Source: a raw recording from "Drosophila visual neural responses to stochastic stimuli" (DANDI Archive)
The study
The authors image neurons of the motion-detection circuit in the optic lobe of living fruit flies during visual stimulation. They alter ion channel expression in single cell types to ask how the timing of the inputs to the direction-selective T4 and T5 cells sets the speed tuning of motion detection.

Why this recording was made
It is one of many in a collection comparing Mi1 neurons, excitatory medulla inputs to T4 (light-edge) cells, in control flies and in flies with the potassium channel slowpoke overexpressed or knocked down by RNAi. This female overexpresses slowpoke in Mi1. Mi1 carries GCaMP6f (brighter when calcium rises), imaged by two-photon microscopy at 930 nm. One grey fluorescence panel; no structures labelled; scale not recorded. The clip is an excerpt (raw frames 6517-7296 of 11576), 195 frames over 0-59.69 s, about 0.31 s apart, each averaging 4 raw frames, so faster changes are blurred. Times assume 13 Hz (the series header says 3 Hz, taken to be an error). Stimuli shown during the clip are not stored. Stored frames appear already motion-corrected, so margins or jumps may be artefacts; horizontal stripes or uniform flicker are probably stray stimulus light. Contrast is fixed; bleaching is uncorrected. The clip was not chosen for its content and may be uneventful.

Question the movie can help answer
Does Mi1 fluorescence change over the minute and, if so, where, when, and together or separately across the field?

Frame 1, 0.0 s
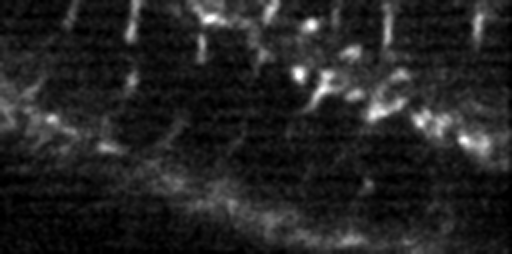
The Mi1 neurons here belong to the fly's ON motion pathway, with one Mi1 in each visual column of the medulla. From other work, Mi1 receives input from the lamina neuron L1 on dendrites in layers M1 and M5, and chloride-channel inhibition at several synapses inverts the sign so that brightening excites the cell, whose output region lies in M9-M10 (PMC6845231). There it releases acetylcholine onto T4 dendrites in M10. Slowpoke is a calcium-activated potassium channel; with more of it, Mi1 would probably repolarise sooner and signal more briefly, shifting the input timing that T4 uses to tune to speed. GCaMP6f reports the resulting calcium, though far too slowly averaged here to resolve that timing.

At this moment several columns are cut lengthwise: roughly parallel, regularly spaced neurites look like Mi1 axons, and the thick, knotted processes in a row at their ends are probably M5 arbors. A fainter, diffuse band curves along a neighbouring layer, probably M1, because in a control fly with the same arrangement the cell bodies lie just beyond that band; none is visible here, so the identity stays tentative. GCaMP6f is clearly brighter in some arbors than others, but one frame cannot separate higher calcium from more indicator or better focus. This serves as the reference, not evidence of activity; only changes over time will show whether columns respond together or separately.

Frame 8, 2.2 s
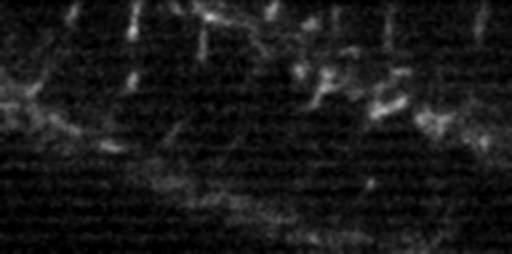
Calcium is falling in many Mi1 processes after a brief high, most strongly in one group of columns. The varicose arbors in that group mostly peak in GCaMP6f signal around 0.3 s, then fall two- to threefold by 2.2 s. The fade is staggered: a rounded varicosity among the axons, the axons above the row and the outermost arbor weaken by about 1.2 s, while the Y-shaped arbor and its neighbouring bouton stay bright until then, or even peak then, and drop mainly after 1.5 s. The leftmost axons change little, but the knotted process nearer the middle loses about two-fifths of its signal and the near end of the diffuse band about a third; the rest of the band roughly halves. The arbors that dim keep their outlines, which argues against a focus shift, and the uneven loss argues against an overall light change.

This fits retinotopic Mi1 cells each following light in its own patch of visual space, with calcium being cleared as L1-driven excitation wanes. The decline outlasts GCaMP6f's usual decay, so input probably tapered rather than stopped abruptly; without the stimulus record, that remains a guess.

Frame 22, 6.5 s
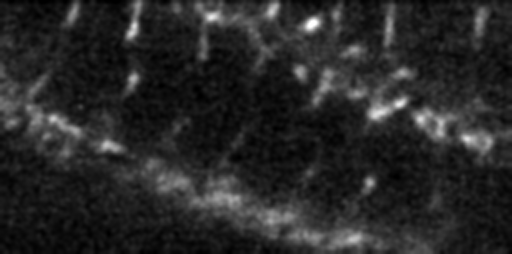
Separate groups of Mi1 columns now have their own calcium transients, and then activity becomes broader. The arbors that had been fading stay low to 4.3 s. By 4.9 s the outermost one brightens severalfold with its neighbours, while the opposite end stays dim. It falls back by 5.8 s, just as the opposite arbors and several axons strengthen, and partly recovers by 6.5 s, when a bouton among the axons also peaks. The diffuse band climbs more gradually from about 4.3 s and is clearly brighter by 6.5 s.

Opposite changes at the two ends argue against a single gain or light change, and fit columns receiving L1-driven excitation at different times. The sub-second rise and fall suit brief excitation followed by GCaMP6f decay. The broader rise at 6.5 s could be shared input, though a small focus shift may contribute. Stray-light stripes fade after 4.3 s, so the stimulus may have changed, but its content is unknown.

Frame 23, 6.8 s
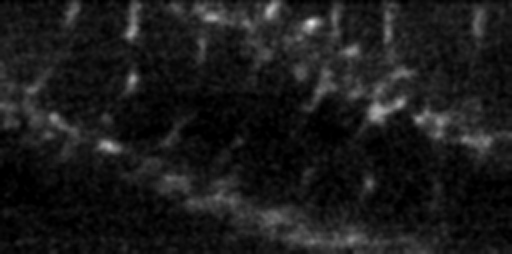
The broad GCaMP6f rise seen at 6.5 s falls back within one sample, and the drop is shared by both layers. After allowing for the darker stray light, the diffuse band loses about 40% of its signal in its middle and far stretches and at its near end, and the outermost, ring-shaped and inner arbors and the axons lose roughly a quarter to two-fifths. The small varicosity at the near end of the band and the Y-shaped arbor hold best, losing about a sixth to a quarter.

The overall pattern of bright processes stays about as similar between these two samples as between any others, so a large focus shift is unlikely. A few fine neurites between the layers do change form, one broken patch becoming a continuous oblique process, so the slice may move slightly and contribute a little.

A fall of this size in 0.3 s is close to what GCaMP6f allows, given reported calcium dissociation rates of 1-5 per second at room temperature (PMC5138832). Calcium therefore probably began to clear in many columns together, which leaves shared input at 6.5 s plausible, alongside the opposite-going transients before it.

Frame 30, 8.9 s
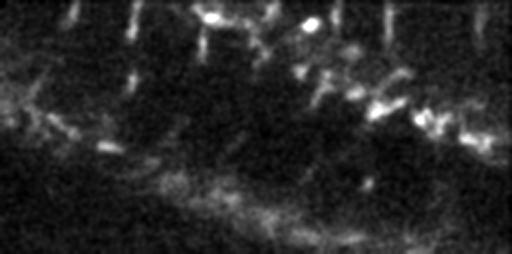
Calcium surges across both layers of Mi1 arbors, most strongly in the group that was active at the start, after about two seconds at a low level. From 7.1 to 8.3 s these arbors only flicker, along with much of the field. By 8.6 s the outermost arbor and the knotted process near the axons have begun to brighten. By 8.9 s the Y-shaped and ring-shaped arbors, their neighbouring boutons and the rounded varicosity join in, and the whole row shines strongly, two- to threefold above 8.3 s.

The rest of the field rises too, but less: the knotted process more than doubles, the diffuse band's middle and far stretches roughly double, and the axons and near end of the band at the opposite side gain about a tenth to two-fifths. Stray light also rises, but the gains remain after allowing for it, and they are too uneven for a simple light change. Many Mi1 columns were probably excited nearly together, with the strongest drive in adjoining outer columns. The outermost arbor led, as it did in the earlier fade, which could reflect a stimulus edge crossing columns, but one sample's lead is weak evidence. Most slender axons brighten less than the varicosities, perhaps because they hold less membrane and indicator in the slice or fewer calcium channels.

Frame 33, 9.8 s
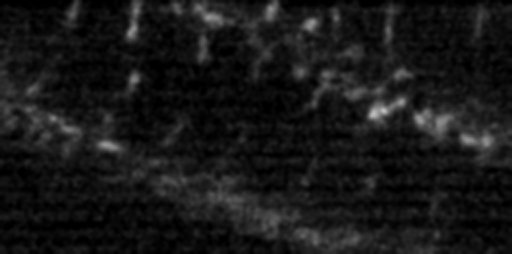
The surge in the Mi1 columns is ending across the field, with calcium being cleared over less than a second. The outermost arbor and the rounded varicosity near the axons lose about a third by 9.2 s, whereas the Y-shaped arbor and its ring-shaped neighbour lose less by then and go on dropping through 9.5 s. After that the decline slows, leaving these arbors above their surroundings at 9.8 s.

The outermost arbor again changes first, modestly strengthening the idea that excitation passes across columns in sequence. This fall is close to what GCaMP6f decay would give after brief L1-driven input, unlike the longer first fade; without a control, it says nothing about extra slowpoke.

The decline is not confined to the outer group: the leftmost axons, the knotted process and the near and far stretches of the diffuse band also fall, by about a quarter to more than half by 9.8 s. That supports a response shared by many columns at 8.9 s, strongest in the outer ones. The background darkens as well, which exaggerates the raw change, though the fall remains after allowing for it. Stray-light stripes return at 9.8 s, hinting at a stimulus change.

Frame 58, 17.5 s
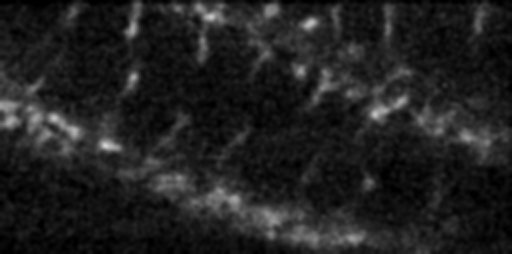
Mi1 calcium first surges in a sequence along one row of arbors, then rises more broadly in both layers. The outermost arbor peaks at 10.2 s together with the ring-shaped arbor, which stays high to 10.5 s; the forked arbor and the boutons inward of it peak at 10.8 s, when the outermost is already fading. The bouton beside the fork reaches about five times its resting signal. The row falls by 12.3 s and stays low through 15.1 s. With the opposite end changing little, this suits local excitation passing inward across adjoining columns, though a few samples cannot establish the order firmly.

From 15.4 s, as the stray-light stripes give way to irregular flicker, GCaMP6f rises in many columns: a bouton among the axons flashes at 15.7 and 16.3 s, and the diffuse band, its near end and the forked arbor all strengthen by 15.7-16.0 s. The band then fluctuates, and its near end peaks at 17.5 s while the inner row weakens. Uneven change argues against stimulus light alone, though a focus shift may contribute.

Oblique neurites span the two layers, as expected if the knotted row is M5 and the band M1, both of which receive L1 input; the M9-M10 terminals that contact T4 would then lie outside this field.

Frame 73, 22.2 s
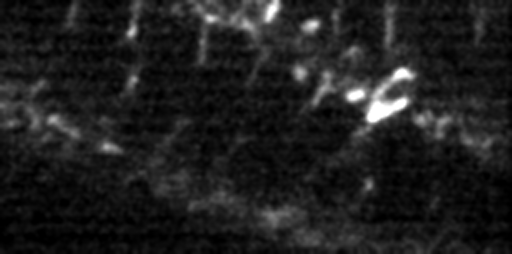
One Mi1 column now becomes far more active than its neighbours, after a last broad response in both layers. At 18.5 s the outermost arbor, several axons, boutons above and inward of the fork, and the whole probable M1 band brighten together; by 19.1 s nearly all have dropped, at about the rate GCaMP6f decay allows.

Stray-light stripes return at about 19.7 s, and the activity turns local. The forked arbor and the bouton beside it climb in steps, with a dip at 21.2 s, and by 22.2 s the fork reaches its strongest signal so far. The ring-shaped arbor outward of it peaks at 20.3-20.9 s and fades, the outermost declines, and a rounded varicosity inward peaks at 20.9 s. Both prongs rise with fixed outlines while outer neighbours weaken, which argues for calcium over focus or stripe light. The prongs, and perhaps the bouton, probably belong to one cell seeing sustained or repeated brightening. A short varicose neurite farther along the axon row builds from 21.5 s to a flare at 22.2 s.

The neurite below the forked arbor becomes visible, slanting toward the band, yet the band shows no comparable surge; this cell's M1 arbor may lie outside the plane.

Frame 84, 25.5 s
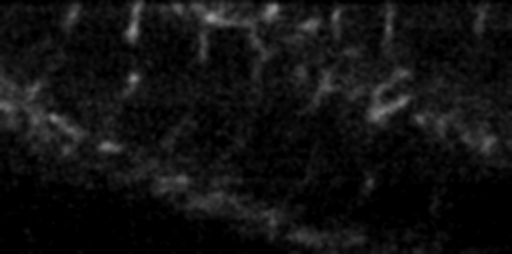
The highly active Mi1 column now returns to rest, and calcium leaves both prongs of its forked arbor together, which supports their belonging to one cell. GCaMP6f is highest at 23.1 s and still strong at 23.4 s (display clipping could hide an earlier fall), then drops through 24.0 and 24.3 s until the arbor is only faintly visible at 25.5 s. Spread over about two seconds, this decline is slower than indicator decay alone, so excitation probably tapered rather than stopped abruptly.

The neighbouring bouton dims sooner, by 23.4 s, lingers at 24.3 s and almost vanishes by 24.9 s. That different course weakens my suggestion that it belongs to the same cell, though a focus change could contribute. The neurite slanting below the fork fades too, while the varicose neurite in the axon row had already lost its flare by 22.8 s.

Most axons and the probable M1 band persist, with no matching collapse, so the loss is local. The stripes end at about 24.6 s, just as the fork nears rest. The band's brightening at 24.9 s comes with a raised background, so it is poor evidence of activity.

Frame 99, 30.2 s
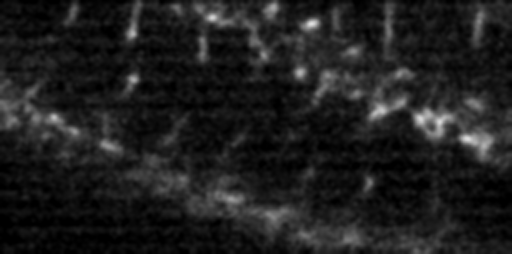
Calcium rises abruptly in the two outermost Mi1 arbors of the probable M5 row, after several seconds with only modest activity there. Both are weak at 29.5 s and shine strongly by 30.2 s, one of them resolving into a ring of varicosities, while the two-pronged arbor just inward brightens less. Small boutons also sharpen, so a focus shift may contribute. The row at 27.1 s offers a fairer comparison, because much the same boutons and processes were in view: the outer arbors are now brighter than then, while the probable M1 band is no brighter. That favours local calcium entry, probably L1-driven excitation of adjoining columns. Stripes of stray light reappear, hinting at a stimulus change.

Earlier, a knotted process among the axons stayed bright from 26.2 to 28.6 s despite changing focus and background, then weakened. The axon below it strengthened twice, at 26.5-26.8 and 28.0-28.6 s, suggesting a longer response in another column. The near end of the band and its small varicosity were also raised from 27.4 to 28.6 s, so neighbouring columns probably took part. A brief, wider brightening at 26.8-27.1 s also reached the outer row and the band, and faded by 27.4 s.

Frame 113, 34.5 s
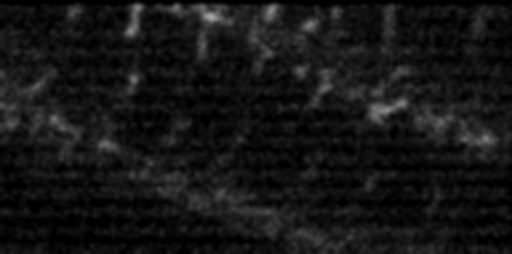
Calcium in the outer Mi1 columns peaks, then clears in two steps. The ring-shaped arbor jumps to the display limit by 30.8 s. The outermost and two-pronged arbors and the boutons just inward also brighten, while axons toward the opposite end barely change, which confirms local excitation beyond any focus change. By 31.7 s the ring has lost most of that surge, about as fast as GCaMP6f decay permits, so strong input probably ended soon after the peak. The arbors then hold an intermediate level to 32.9 s, and the outer two sink by 33.8 s while the two-pronged arbor keeps more signal. In other flies, Mi1 calcium after a light step likewise peaks and decays to a plateau within 2 s (PMC6845231), so weaker continuing input could explain the second step.

A bouton between the layers flares with the ring and outlasts it at 31.7 s, and the stretch of the probable M1 band nearest these columns brightens at 30.8 s and follows the ring's course. These could be M1-side parts of the same columns, but no continuous neurite shows it. The band and several axons also dim by 34.5 s, so a shift in the imaged slice may exaggerate the late decline.

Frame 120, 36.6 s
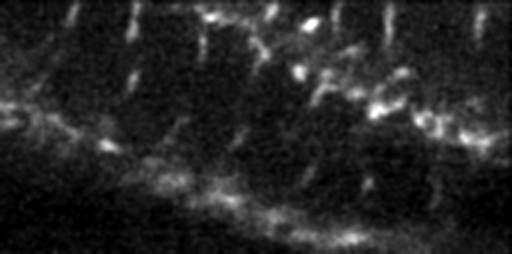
Mi1 calcium probably rises across many columns at once at 36.6 s, after about two seconds of low, flickering activity. The two-pronged, ring-shaped and outermost arbors of the probable M5 row strengthen together within one sample, roughly doubling, as do the boutons just inward and among the axons. The probable M1 band, which had recovered gradually since 34.5 s, brightens further along its middle and far end. Both layers join, as expected if widespread brightening drives L1 input onto Mi1 dendrites in M1 and M5.

Focus may also contribute, because varicosities sharpen and the oblique neurites between layers change form. Yet the ring was resolved at 34.8 s and was much dimmer, and the leftmost axons and near end of the band change less than the outer arbors, so focus alone is an unlikely explanation. Stray light rises in the upper part of the field while darkening beyond the band, but most of the gain remains after allowing for it. This is again a period of flickering light without stripes, as in the earlier broad rises at 6.5, 8.9 and 18.5 s. A single sample cannot establish shared input; persistence followed by GCaMP6f-like decay would strengthen it.

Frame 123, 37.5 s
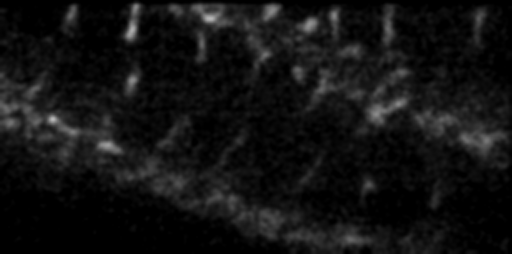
Calcium is clearing from the Mi1 columns after the brief rise at 36.6 s, and the way it decays supports a real response. The two-pronged arbor gives good evidence: its outline stays recognisable while GCaMP6f drops sharply by 36.9 s, then fades more slowly to 37.5 s, as expected for indicator decay after short L1-driven input. The ring and the bouton just inward lose most of their excess by 36.9 s, whereas the bouton among the axons loses about half by then, lingers to 37.2 s and fades later.

The middle and far end of the probable M1 band decline part-way by 36.9 s, hold to 37.2 s and fall again by 37.5 s, when the background also darkens, so reduced light probably adds to the raw drop. The axons and near end of the band at the opposite side rose little and largely keep their signal. The ring blurs and the oblique neurites lengthen, showing that the imaged slice shifts too. Both layers therefore took part in a short shared response, strongest in the outer columns and the stretch of band beside them; the opposite end contributed little, so it was broad rather than field-wide.

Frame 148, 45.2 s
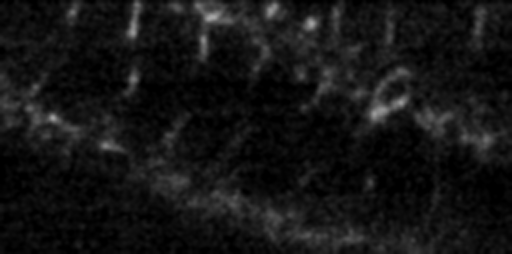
The Mi1 column with the forked arbor goes through a second long calcium episode, about 20 s after its first. After a dim, hazy field at 38.8 s and a brief gain at the near end of the probable M1 band around 39.4-39.7 s, the fork and the bouton beside it climb together at 40.0 s. The bouton reaches about four times its resting signal by 40.3 s, and the fork peaks at 40.6 s, at the display limit, while the outer arbors rise little and sink by 41.2 s. A rounded varicosity farther inward brightens at 40.3 s and peaks at 41.5 s, so adjoining columns share the episode. The fork is still strong at 42.8 s, weakens by 44.0 s and is near its starting level at 45.2 s. Lasting several seconds, the episode outlives GCaMP6f decay, so L1-driven excitation was probably sustained or repeated in this patch of visual space.

The neurite below the fork becomes visible with it, but the M1 band dims slightly, so neither focus nor stripe light explains the local rise. Stripes accompany both episodes, hinting at a similar stimulus. At 45.2 s the prongs join in a loop, supporting one cell. The neighbouring bouton surges in both episodes but on a different course, so its ownership remains unsettled.

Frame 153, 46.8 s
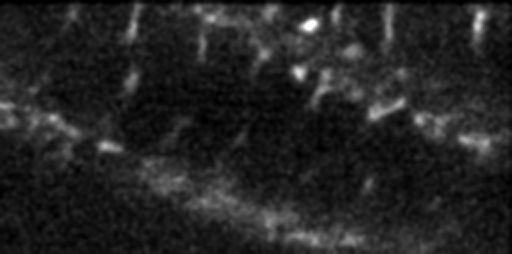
Mi1 calcium probably rises in many columns together at 46.8 s, after more than a second in which the forked arbor's long episode finishes and the rest of the field stays quiet. Two boutons among and just below the axons gain GCaMP6f signal most, roughly doubling; one had begun to brighten by 46.5 s, as had the outermost axon, which nearly triples. The outer arbors of the probable M5 row and the probable M1 band, including its near end, then strengthen within one sample, whereas the axons at the opposite end hold or gain only slightly. This resembles the joint rise at 36.6 s and fits L1-driven excitation of several adjoining columns, reaching the input arbors in both layers.

The background is raised too, and varicosities sharpen, so light and focus inflate the change, though the gains remain after allowing for the light and neither readily explains their unevenness. The fork's lower limb brightens while the upper one, which closed the loop at 45.2 s, stays faint, suggesting a slightly different slice through that arbor. Whether the signal persists will help decide.

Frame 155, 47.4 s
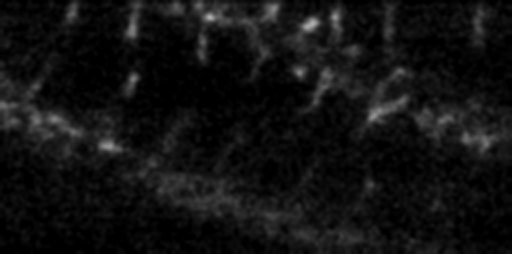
Calcium in the outer Mi1 columns stays high for one more sample, then clears, which supports a brief real response at 46.8 s. At 47.1 s the background has already begun to darken, yet the two boutons and outer arbors keep or gain GCaMP6f signal, and the forked arbor and the process beside it brighten further. Stray light therefore did not create the rise. By 47.4 s all of these have dimmed, by a third to a half or more, about as fast as indicator decay after short L1-driven input would allow. The outermost axon, among the first to brighten, is already fading at 47.1 s.

The middle and far end of the probable M1 band hold their signal at 47.1 s and halve by 47.4 s with the outer arbors. The near end falls a sample earlier, at 47.1 s, and then stays level, while the left axons change little throughout. The response was therefore strongest and longest in the outer columns, with a briefer, weaker gain at the near end. The fork's upper limb becomes clearer at 47.1 s and oblique neurites lengthen, so a shifting slice may exaggerate the fall.

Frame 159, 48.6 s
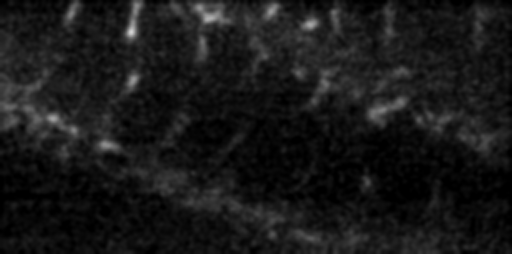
The outer Mi1 columns settle back towards rest after their brief response, and no new calcium surge follows in this interval. The forked arbor loses most of its remaining excess by 47.7 s and then flickers at a lower level, its upper limb nearly gone by 48.6 s. The outermost arbors and the bouton below the axons also end dimmer, apart from a brief sharpening at 48.3 s. The near end of the probable M1 band sharpens in that same sample and fades in the next, which suits a shifting slice better than shared excitation.

One axon near the opposite end strengthens steadily, gaining about a third in GCaMP6f signal from 47.7 to 48.6 s, while the outer axons weaken. With its deeper segment showing little gain, and focus changing, this could be a weak response in that column or simply better focus.

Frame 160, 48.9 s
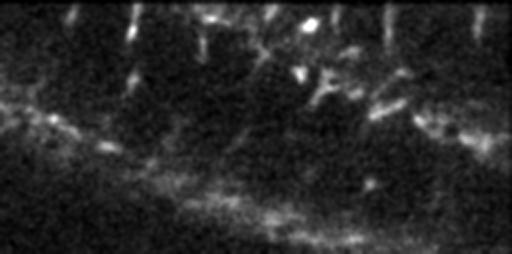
Mi1 calcium probably rises again in many columns, about two seconds after the response at 46.8 s and in much the same set of processes. Within one sample the ring-shaped and outermost arbors of the probable M5 row gain GCaMP6f signal most, together with the boutons among and just below the axons; all more than double. The forked arbor gains less, mainly in its lower limb. The middle and far end of the probable M1 band also double or more, and its near end gains about a quarter to two-fifths, while the left axons hold or rise slightly.

That repeated, uneven pattern, reaching both layers and both ends of the band, fits renewed L1-driven excitation of many columns, strongest in the outer ones, better than a field-wide light change. Stray light is raised at the same time, but the gains remain after allowing for it. Focus may contribute: the ring resolves into separate varicosities, the outer axons sharpen, and the fork's upper limb regains a continuous process. Because such sharpening has accompanied each joint rise, a recurring slice shift remains an alternative until the signal's decay is seen.

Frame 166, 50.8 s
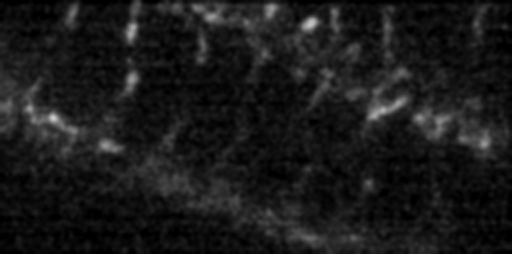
Calcium now rises across nearly the whole field of Mi1 processes for about a second and then clears, so the rise at 48.9 s looks like a real, widely shared response rather than a recurring slice shift. At 49.5 s axons, arbors of the probable M5 row and the probable M1 band are all raised from end to end, and the band's near end shows its strongest signal so far. The outermost arbor, the fork's lower limb and the bouton between the layers reach a GCaMP6f peak at 49.8 s, the last at several times its resting level. Most of these drop by about half by 50.2 s, sink further by 50.5 s and then level off. The build-up suggests L1-driven excitation continued until near the peak, and the steep fall fits indicator decay after it stopped. Stray light flickers strongly at 48.9 and 49.5 s, as if overall brightness were changing, but the gains remain after allowing for it and persist when it falls.

The interlayer bouton follows the outer arbors, as it did around 30.8 s, supporting its place in a responding column. The band's middle and far end fade by 50.2 s. The near end declines more slowly, and a lower axon segment beside it peaks at 49.8-50.2 s, so columns at the opposite end responded too, with a slower decay.

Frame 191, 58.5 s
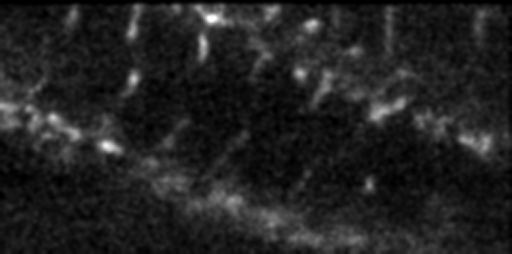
Mi1 calcium goes through several separate responses, ending higher mainly at the end of the field away from the outer group. Much of the field dims at 52.0 s. At 52.3-52.6 s, with stripes present, a bouton among the axons nearly triples, the neighbouring varicose neurite and the inner arbors also brighten, and the outermost arbors hardly take part: a local response, fading by 54.5 s.

After the stripes give way to flicker at about 54.8 s, activity broadens again. A bouton above the fork is bright at 55.4 and 56.0 s and peaks at 56.3 s, when outer axons, the ring-shaped and outermost arbors, the knotted process and the whole probable M1 band rise together; most have fallen by 57.2 s. At 58.5 s the small varicosity at the band's near end gains GCaMP6f signal most, and the knotted process among the axons and the axon below it surge together, repeating their pairing at 28.0-28.6 s and strengthening the case for one column. The near-end varicosities strengthen with them.

The forked arbor ends near its 50.8 s level, while the outermost is somewhat higher. The background is raised at 58.5 s and varicosities sharpen, so light and focus exaggerate that rise, and the band's broader gain there is weaker evidence.

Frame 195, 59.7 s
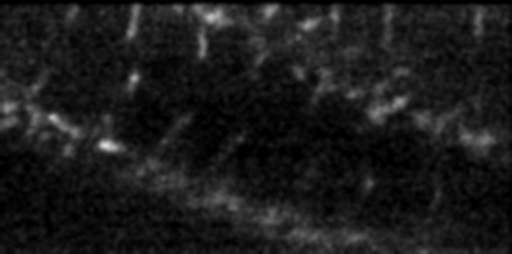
Calcium rises briefly across many Mi1 columns and then clears, so the response at 58.5 s spread rather than staying at the opposite end. At 58.8 s the bouton among the axons more than doubles, the boutons and process beside the forked arbor, the fork and the outermost arbor gain GCaMP6f signal together, the probable M1 band gains about a quarter, and the knotted process and near-end varicosity stay high. Sharper outlines and a closed loop at the fork mean focus may contribute. Most of these fade over the next 0.9 s, roughly as expected for indicator decay after short L1-driven input. The bouton among the axons holds longer than its neighbours, and the fork's lower limb outlasts its upper one.

The knotted process then dims, while the small near-end varicosity dips and recovers by 59.7 s. Over the minute, stray light alternated about every 5 s between steady stripes and irregular flicker. During stripes Mi1 columns mostly responded in local groups over seconds; during flicker both layers often rose together for a second or less, nearly field-wide at 8.9, 49.5 and 58.8 s. This fits two kinds of stimulus reaching retinotopic columns, but the stimulus is unrecorded and slowpoke's effect cannot be judged from one fly.

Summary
From other work, Mi1 neurons relay L1's light-increment signal, column by column, from dendrites in M1 and M5 to outputs in M9-M10 (PMC6845231), where they contact T4. GCaMP6f here probably shows axons, M5 arbors and an M1 band, because cell bodies lie beyond the matching band in a control fly, although the layers are unlabelled. Stray light alternates about every 5 s between steady stripes and irregular flicker. During stripes, activity is mostly local and lasts seconds: outer and inner arbors at 0-2 s, a sequence along the row at 10.2-10.8 s, the forked arbor at about 19.7-25.5 and 40-45 s, the ring-shaped arbor at 30.2-33 s, and a bouton among the axons at 52.6 s. During flicker, both layers often rise together for a second or less, at 6.5, 8.9, 18.5, 36.6, 46.8-47.1, 48.9-49.8, 56.3 and 58.8 s, usually dimming near the indicator's decay rate. The knotted process and its axon paired at 28.0-28.6 and 58.5 s. This fits retinotopic L1-driven excitation followed by calcium clearance, but the stimulus is unknown and slowpoke's effect cannot be judged from one fly.

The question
Yes: Mi1 fluorescence clearly changes, both separately and together. The best evidence for separate responses is opposite changes at the two ends (4.9-5.8 s), the forked arbor rising as outer neighbours faded (22.2 and 40.6 s) and the ring-shaped arbor's surge (30.8 s). The best evidence for shared responses is 8.9 and 49.5 s, when every structure measured was raised after allowing for stray light, with 58.8 s close behind; the outer columns usually gained most. These rises track the light and persist about one sample beyond it, as a light-driven response would. Shifts of slice may still exaggerate them. Resting signal stayed level over the minute, so bleaching or drift is not needed to explain the lower outer-arbor signal at 59.7 s.

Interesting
First, activity switches between local and widely shared as the stray light alternates. Local patterns and whole-field flicker are probably being shown in turn, but only the light, not the stimulus, is visible. I am confident of the alternation and fairly confident of the link; the stimulus record would settle it.

Second, the forked arbor twice stayed active for several seconds, about 20 s apart, both times during stripes but not in the striped period between, when the ring responded. This could reflect sustained or repeated brightening in its receptive field, or weak adaptation in that cell. The probable M1 band had no matching rise, perhaps because that cell's M1 arbor lies outside the plane. I am confident of the episodes, not the cause; receptive-field mapping with volumetric imaging, in controls too, would test it.

Third, the outermost arbor was early to fade after 0 s, rose first at 8.6 s, and peaked at 10.2 s before the ring (10.5 s) and fork (10.8 s); ring then fork followed again at 20-23 s. A stimulus edge crossing columns, or differences between cells, could explain this. Confidence is low, because the arbors peaked together at 30.8 s; faster imaging with edges moving in opposite directions should reverse the order if the stimulus sets it.

